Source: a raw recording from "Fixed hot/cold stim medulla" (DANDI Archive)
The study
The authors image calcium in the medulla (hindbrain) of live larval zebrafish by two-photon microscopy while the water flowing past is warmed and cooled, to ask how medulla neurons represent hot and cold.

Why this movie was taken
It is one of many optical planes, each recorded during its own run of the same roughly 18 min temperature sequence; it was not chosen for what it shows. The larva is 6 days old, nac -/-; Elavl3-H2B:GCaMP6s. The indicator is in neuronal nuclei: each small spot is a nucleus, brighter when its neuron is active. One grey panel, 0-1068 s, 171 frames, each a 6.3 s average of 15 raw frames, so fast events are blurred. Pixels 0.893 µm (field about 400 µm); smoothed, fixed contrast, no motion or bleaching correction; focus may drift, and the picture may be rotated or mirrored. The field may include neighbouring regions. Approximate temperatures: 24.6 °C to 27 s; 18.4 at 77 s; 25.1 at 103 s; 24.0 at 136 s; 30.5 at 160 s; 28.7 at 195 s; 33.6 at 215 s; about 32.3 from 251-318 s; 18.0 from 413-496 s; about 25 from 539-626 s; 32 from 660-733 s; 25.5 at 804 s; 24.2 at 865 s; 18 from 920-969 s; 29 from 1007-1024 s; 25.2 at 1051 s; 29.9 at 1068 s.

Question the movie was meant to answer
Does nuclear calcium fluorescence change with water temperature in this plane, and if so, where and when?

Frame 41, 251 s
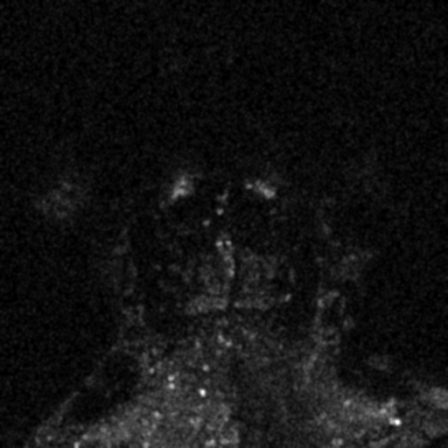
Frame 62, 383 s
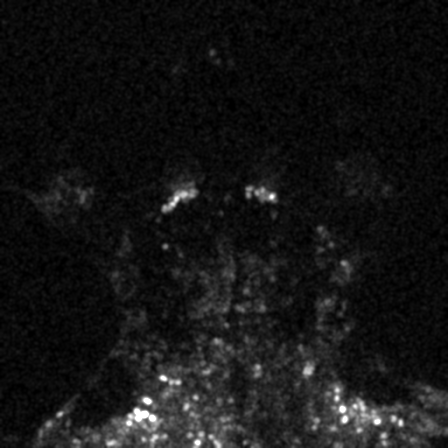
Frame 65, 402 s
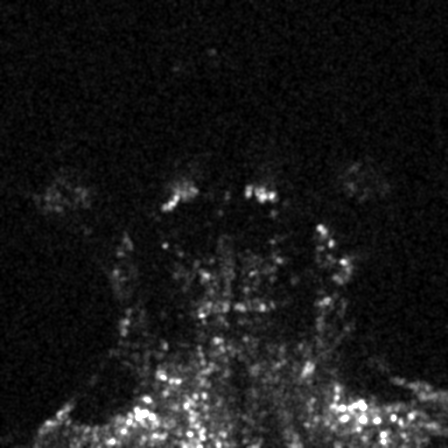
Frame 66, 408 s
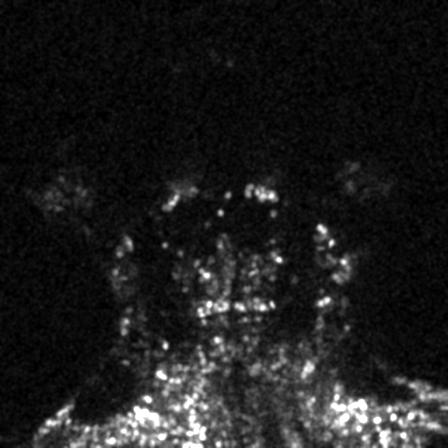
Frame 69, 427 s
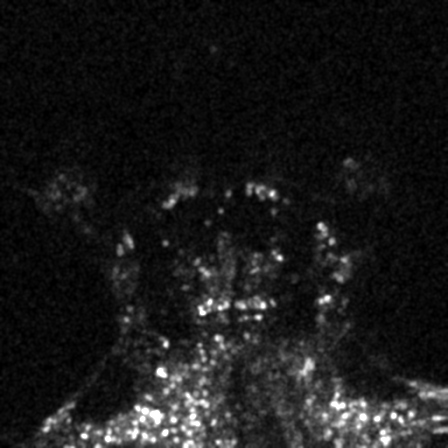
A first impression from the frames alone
The cold-recruited bands also hold nuclei that light in all three warmings. Seen: two nuclei at nearly the same positions, one at the lateral end and one near the midline, are bright at 214, 666 and 1005 s, with fainter neighbours in the other half. The same bands are strongly recruited near 18-20 °C in all three coolings. Inference: hot and cold cells may be interleaved in one structure, or some band cells may answer both thermal extremes, as a salience or aversion signal would. The bands shift and bow by a few micrometres with heat, so cell identity between hot and cold is uncertain.

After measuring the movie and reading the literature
One hindbrain spot answers both heating and cold
In one larval zebrafish, one spot in a transverse row of ventral hindbrain cells (and probably a second) lit in three of three warmings that named the finding and at the same place in two of three coolings, while close neighbours lit only in the cold; whether each spot is one nerve cell, and whether temperature itself or swimming drives it, was not tested.

The claim is that a cold-recruited row of hindbrain nuclei also holds cells that light on warming. The test it most needs, depth, could not be run: adjacent planes are not available and the plane probably moves in z when the water warms. What follows is in-plane evidence.

The heat-lit spots are real. With the bands masked out of the registration, the lateral spot exceeds baseline by 5 sd in 14 of 15 frames of the three named warmings, weakly in a fourth (2 of 4 frames), and in 0 of 10 frames after two warmings that ended near 25 °C. It is lit in all 17 frames of the two long coolings, at the same place within about 1.4 px. In the first cooling the local peak is 4 px away, so the count of coolings at that place is two of three. The near-midline spot is lit in 13 of 15 named warm frames and all coolings, but its cold peak is 3 px off, with a brighter neighbour dominating in the long coolings. Two cells remain as likely as one there. A neighbour in the same half lights in the cold and in 0 of 19 warm frames.

The stated refutation, an unchanged nucleus carried in from another layer, is unlikely. Neutral frames matched for displacement are dark, and so are neutral frames whose surroundings look nearly as alike as other hot frames do. The third response is not leftover cold signal: the lateral spot sinks to 36, then rises to 84 in one frame.

An unguided search finds 6 of 141 cold nuclei also hot, against 1.4 expected (maximum 4); only these two also pass the third warming. Of five other movies, one plane of the same fish has 4 of 88, just above its null maximum of 3, but none passes the third warming. The other two planes of this fish and both other fish are at chance.

Processing could have shaped this. Each frame averages 15 raw frames over 6.3 s while tissue moves up to about 3 px, and 1.3 px smoothing plus the depth of the optical section could merge two close nuclei into one spot. The display nearly clips in the cold, so cold sizes are lower bounds. None of this makes a warm response out of nothing, as the neighbour shows.

Seen: spots at one place in heat and cold. Untested: single-cell identity, thermal drive versus swimming or arousal, and any meaning such as salience. The nearest known cells are the fly's broadly tuned projection neurons (PMC10624821); in larval zebrafish, separate heating-rate and cold cells are reported (PMC10310322). What is left as new is a possible hot-and-cold cell in one fish's ventral hindbrain.

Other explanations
1. Two cells at nearly the same x,y, one hot and one cold, stacked in z. About 30% for Lat, 50% for Med. For: z motion likely, C1 shift of Lat, Med peak jumping from 307,222 to 302,226 at H3. Hot frames resemble cold frames less (0.54-0.59) than they resemble each other (0.73-0.76), so the plane may differ, although activity also lowers that number. Against for Lat: no jump from C3 through the trough to H3.
2. Unchanged bright nucleus carried into the plane (the stated refutation). About 7%. Against: dark in frames matched for displacement and for surrounding structure. Not excluded, as the structure match is indirect.
3. Swimming or arousal at both extremes. About 35%, compatible with broad tuning. For: one-sided bursts at frames 104 and 171; PMC10310322 reports swim-start neurons in medial hindbrain. Against: signals last about 30 s. Not testable here.
4. Slow decay of the cold response explaining H3: under 5% (dip, then rise).
5. Direct effect of temperature on the indicator: under 3% (neighbour 0 of 19 hot frames).

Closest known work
PMC10624821 (opened in passages; Drosophila), nearest in response type: 'broadly tuned' TPN-III neurons give transient ON responses to heating or cooling. Same: both signs, transient. Differs: fly, identified cells with known inputs, rate of change rather than approach to an extreme.
PMC9946826 (opened in passages; mouse posterior insula): cells responding to cooling and warming among tuned ones. Differs: mammalian cortex, short forepaw stimuli.
PMC10310322 (opened in passages; larval zebrafish), nearest in animal and region: heating-rate cells in hindbrain, cold-excited cells in hind- and midbrain, a highly nonlinear cluster. Differs: the passages read do not describe a cell excited at both extremes; its figures were not seen.
PMC12151342 (opened in passages; larval zebrafish): mixed temperature/behaviour neurons, modelled; no hot-and-cold medulla cells in the passages read.
Left as new: possible hot-and-cold cells in a zebrafish ventral hindbrain row, if the single-cell reading holds.

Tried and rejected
First global registration locked near zero shift and misplaced hot against cold by about 4-7 px; replaced by local template matching. Registration on the bands could pull lit nuclei together, so positions, traces and counts were redone with the bands masked out. A first non-rigid run failed on a library argument and was rewritten. 'Unchanged nucleus moved in' was tested by matched displacement and by structural similarity. Some 'hot' frames in the matched set are dim because they fall before the rise or in the decay (Lat 24 at frame 105, 49 at frames 34 and 164). Baseline-window control gave 0 false hot peaks in three movies and 1 in z6. The 72 displaced maps overlap, so they are a guide and not an independent-sample p value. Withdrawn from the first version: that nothing of this kind lights in z17; a few midline nuclei do light there at frames 26 and 104, at other places.

